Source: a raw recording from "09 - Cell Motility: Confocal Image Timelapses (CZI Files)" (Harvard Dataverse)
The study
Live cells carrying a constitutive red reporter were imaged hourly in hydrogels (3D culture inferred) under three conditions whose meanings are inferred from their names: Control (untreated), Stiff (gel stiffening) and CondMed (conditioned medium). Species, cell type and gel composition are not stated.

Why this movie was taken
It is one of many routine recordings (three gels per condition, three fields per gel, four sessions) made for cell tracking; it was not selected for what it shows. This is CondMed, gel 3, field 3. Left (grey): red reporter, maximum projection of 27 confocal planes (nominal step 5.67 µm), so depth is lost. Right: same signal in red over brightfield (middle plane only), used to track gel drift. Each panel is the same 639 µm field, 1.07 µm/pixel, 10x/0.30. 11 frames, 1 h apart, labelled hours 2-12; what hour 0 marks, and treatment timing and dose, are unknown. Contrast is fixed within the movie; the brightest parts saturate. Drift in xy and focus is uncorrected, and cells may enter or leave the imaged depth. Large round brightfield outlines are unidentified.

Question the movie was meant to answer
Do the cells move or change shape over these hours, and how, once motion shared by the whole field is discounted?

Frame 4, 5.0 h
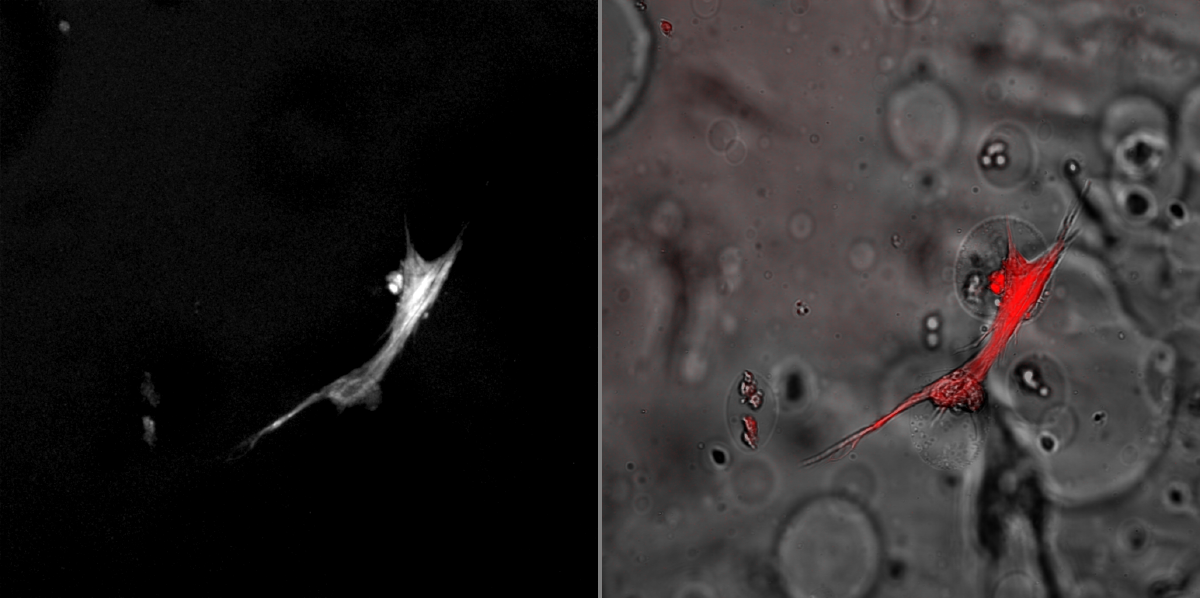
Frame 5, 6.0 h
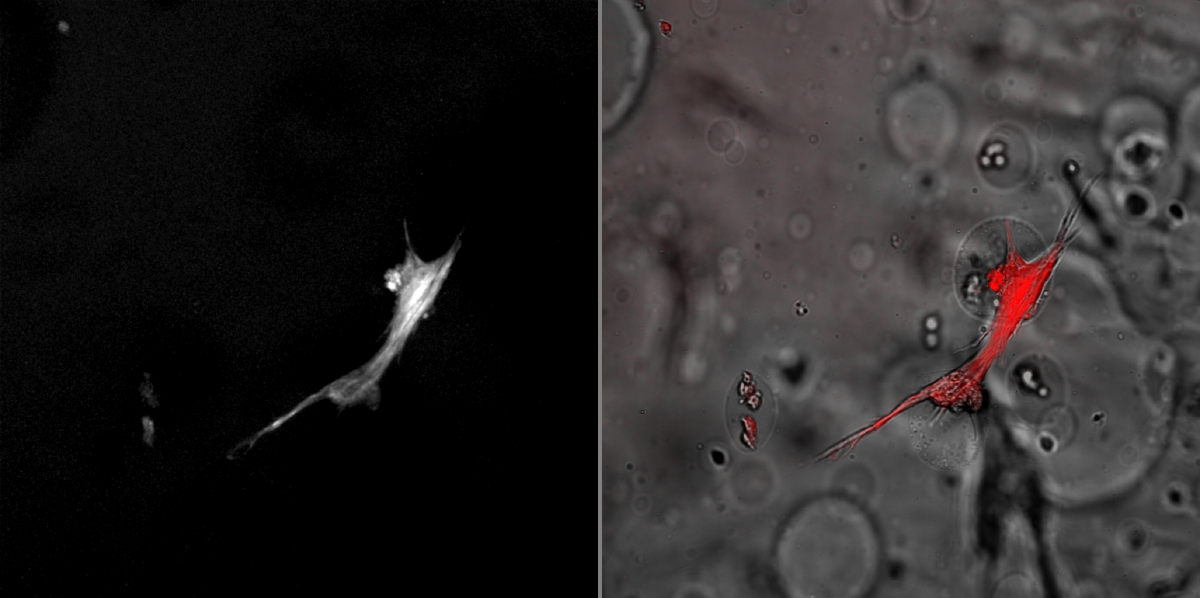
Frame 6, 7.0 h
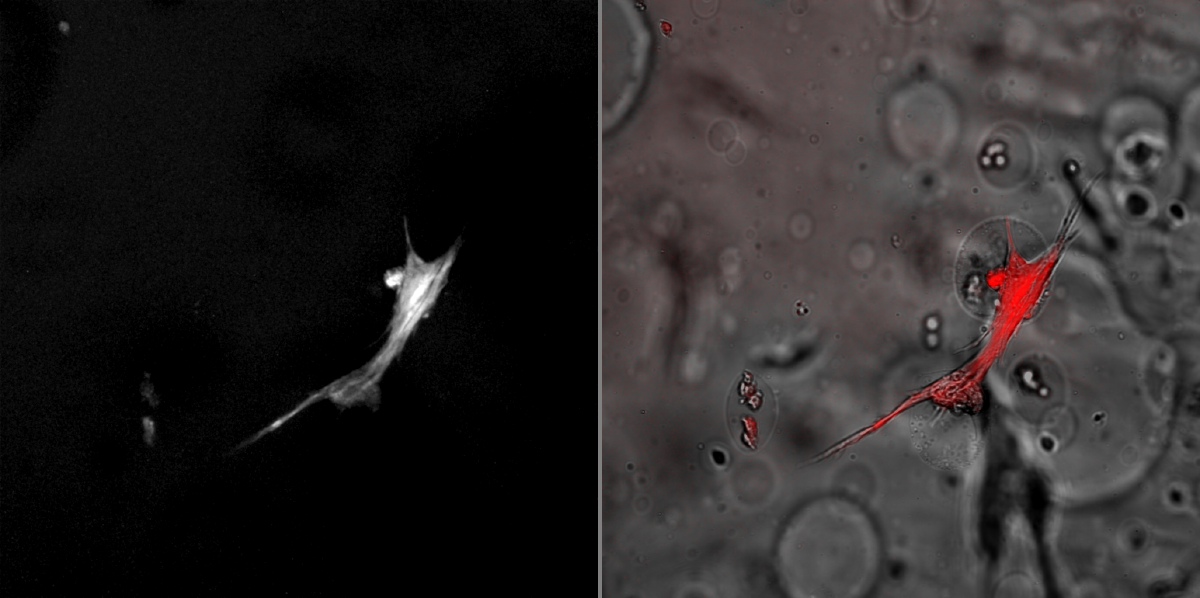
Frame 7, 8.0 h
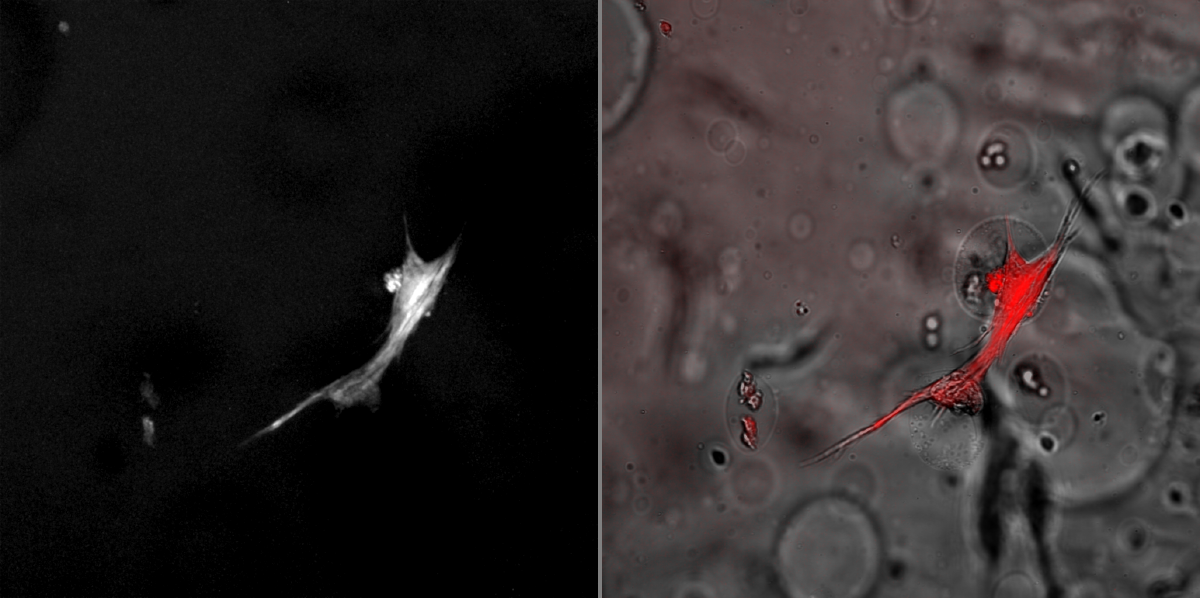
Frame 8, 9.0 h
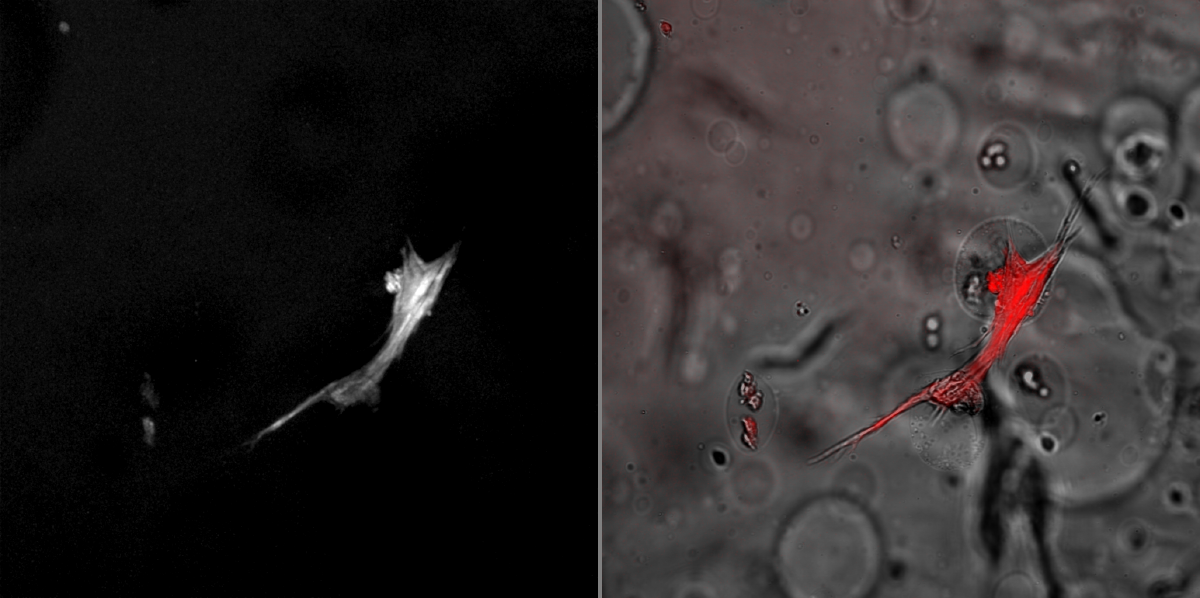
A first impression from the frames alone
A round reporter-free body elongates, folds into a V, opens into a bar of about 100 µm, then stops. Seen: the body is round at 2-4 h, oval at 5 h, V-shaped at 6 h, a bent bar at 7-9 h and a nearly straight bar at 10-12 h. It travels about 70 µm by 10 h while nearby gel features barely move, then looks almost static at 11-12 h. It is the largest shape change and the only clear travel in the field. Known: a rounded cell in a permissive gel can spread into a bipolar spindle over hours. Inference: this is probably a second cell starting to spread, either lacking reporter or lying outside the confocal depth. If so, tracking on reporter alone would miss the most motile object here. A fibre tilting into the plane or a gel fold opening could look similar.

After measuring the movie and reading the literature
Round body shifts, then stretches into a bar
In one field, one blurred round object with no recorded red signal moved about 40 micrometres and then stretched, mainly from one end, into a bent bar about 130 micrometres long; it is most simply a second cell lying above or below the imaged layer, though its identity was not tested.

What could not be tested comes first: there is no stain, z-stack in brightfield, cell-free gel or raw plane, so the body's identity is inferred, from one body in one movie.

The observation itself holds. A dark, blurred body beside the long lower process is compact at 2-4 h (about 27 µm with blur), oval at 5 h, a wedge with a bright spot at 6 h and a bent bar from 7 h, reaching 113 µm at 10 h and 131 µm at 12 h. Its centroid shifts 72 µm from 4 to 10 h, against gel drift of under 4 µm nearby and 1.5 µm for a static shadow. A hole in the red haze follows it from 4 to 11 h. Brightfield is a single plane, so projection did not create it; but defocus sets its apparent width, and one plane cannot tell lengthening from rotation into view. The hole is in a maximum projection and gives no depth.

Measurement splits the event in two. From 4 to 7 h the outline relocates about 42 µm. From 7 to 12 h most of the further shift is one-ended lengthening: the upper-right end advances about 80 µm while the left end withdraws only 10-16 µm and partly reappears after 10 h. This goes against a simple crawling reading. The bend does not straighten. A line fixed in the gel beats a translating bar in 11 of 11 time pairs with an appreciable centroid shift.

'Reporter-free' means no red recorded. Cells in another field lose nearly all red while staying visible in brightfield, so absence of red says little about reporter. Nor is this the largest change: a body at lower right is remodelled over twice the area.

None of five other movies repeats the full sequence. Two of five, one an untreated control, show a red-free body lengthening by eye; tracking did not confirm the control case. A rounded body in a stiff gel stayed round. No treatment effect follows.

The best account is a second cell, probably outside the imaged depth, that shifts and elongates (about 80%). Rotation of an already long cell may contribute; a passive fold (10%) or filament (4%) is not excluded. Rounded and spindle cells moving in synthetic gels are established, as is movement along internal tracks. The record reports no result and no paper was found. The finding is real but biologically ordinary; what remains is a caution about red-only tracking in this field.

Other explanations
These are main alternatives to 'a cell'; (1) and (2) are variants within it. (1) An already long cell, end-on at 2-4 h, that turns or bends into the image plane: ~25%. For: dark disc, wedge plus bright spot at 6 h, no length change before 5 h; blur prevents a volume test. Against: length still rises at 12 h. Untested without z-stacks. (2) Division with two daughters spreading apart: ~4%. For: two arms at 7 h. Against: one continuous bar, no separation. (3) Passive fibre, gel fold or debris: ~10%. For: the line is fixed and the rear barely withdraws, as an opening fold might. Against: compact body first shifts ~42 µm through gel whose features move <4 µm; the front then advances along a fixed line. A rigid translating bar is rejected in 11 of 11 informative pairs; a tilting one is not tested. (4) Filamentous contaminant: ~4%. For: one-ended lengthening on a fixed path with little rear withdrawal. Against: initial whole-body shift, broad body, growth slowing at 10-12 h. (5) Focus drift or lighting alone: ~1%. Clump sharpness halves after the first frame (684 to 325-496) and red brightness rises and falls ~2-fold, but without any matching change in static objects' shape or place.

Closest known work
PMC3857815 (opened, passages read), nearest: fibroblasts and HT-1080 tumour cells in synthetic PEG gels; same: rounded and spindle shapes, movement by front extension, attachment, contraction and rear release, drift subtracted using a non-cellular feature, tracking on projected z-stacks; differs: identified cells, 10-15 min frames. PMC10980809 (opened, passages read): cells follow interfaces and microtracks in bicontinuous gels; same: path-conforming movement; differs: spheroid outgrowth and a designed interface, none shown here. PMC13251587 (abstract only): rounded versus elongated states in 3D gels. What is left as new: only that one mobile body in this field would be missed by red-only tracking.

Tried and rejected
My earlier reading that the body 'slides' through its bend with the rear withdrawing from x=144 to 172 was too strong: the 8 h left end is set by the clump or mask edge, and across thresholds 10-22 the left end goes from 146-154 (7 h) to 165-174 (10 h) and back to 156-169 (12 h), so part is fading. At thresholds 26-30 the left arm drops out altogether by 12 h. A looser first segmentation merged the body with the clump at 8 h; replaced in a check. The first tracking script returned nothing and was rerun. Automatic tracking of the control-gel body was unreliable, and a second dark body at right was lost. Red under the body is at the display floor, so weak reporter cannot be tested. Haze level varies from 0 to 15.5 grey levels between hours, so only ratios within a frame were used. Red brightness of static clumps and a bead rises to 8 h and returns to near its starting value, so net bleaching does not explain absence of red here.

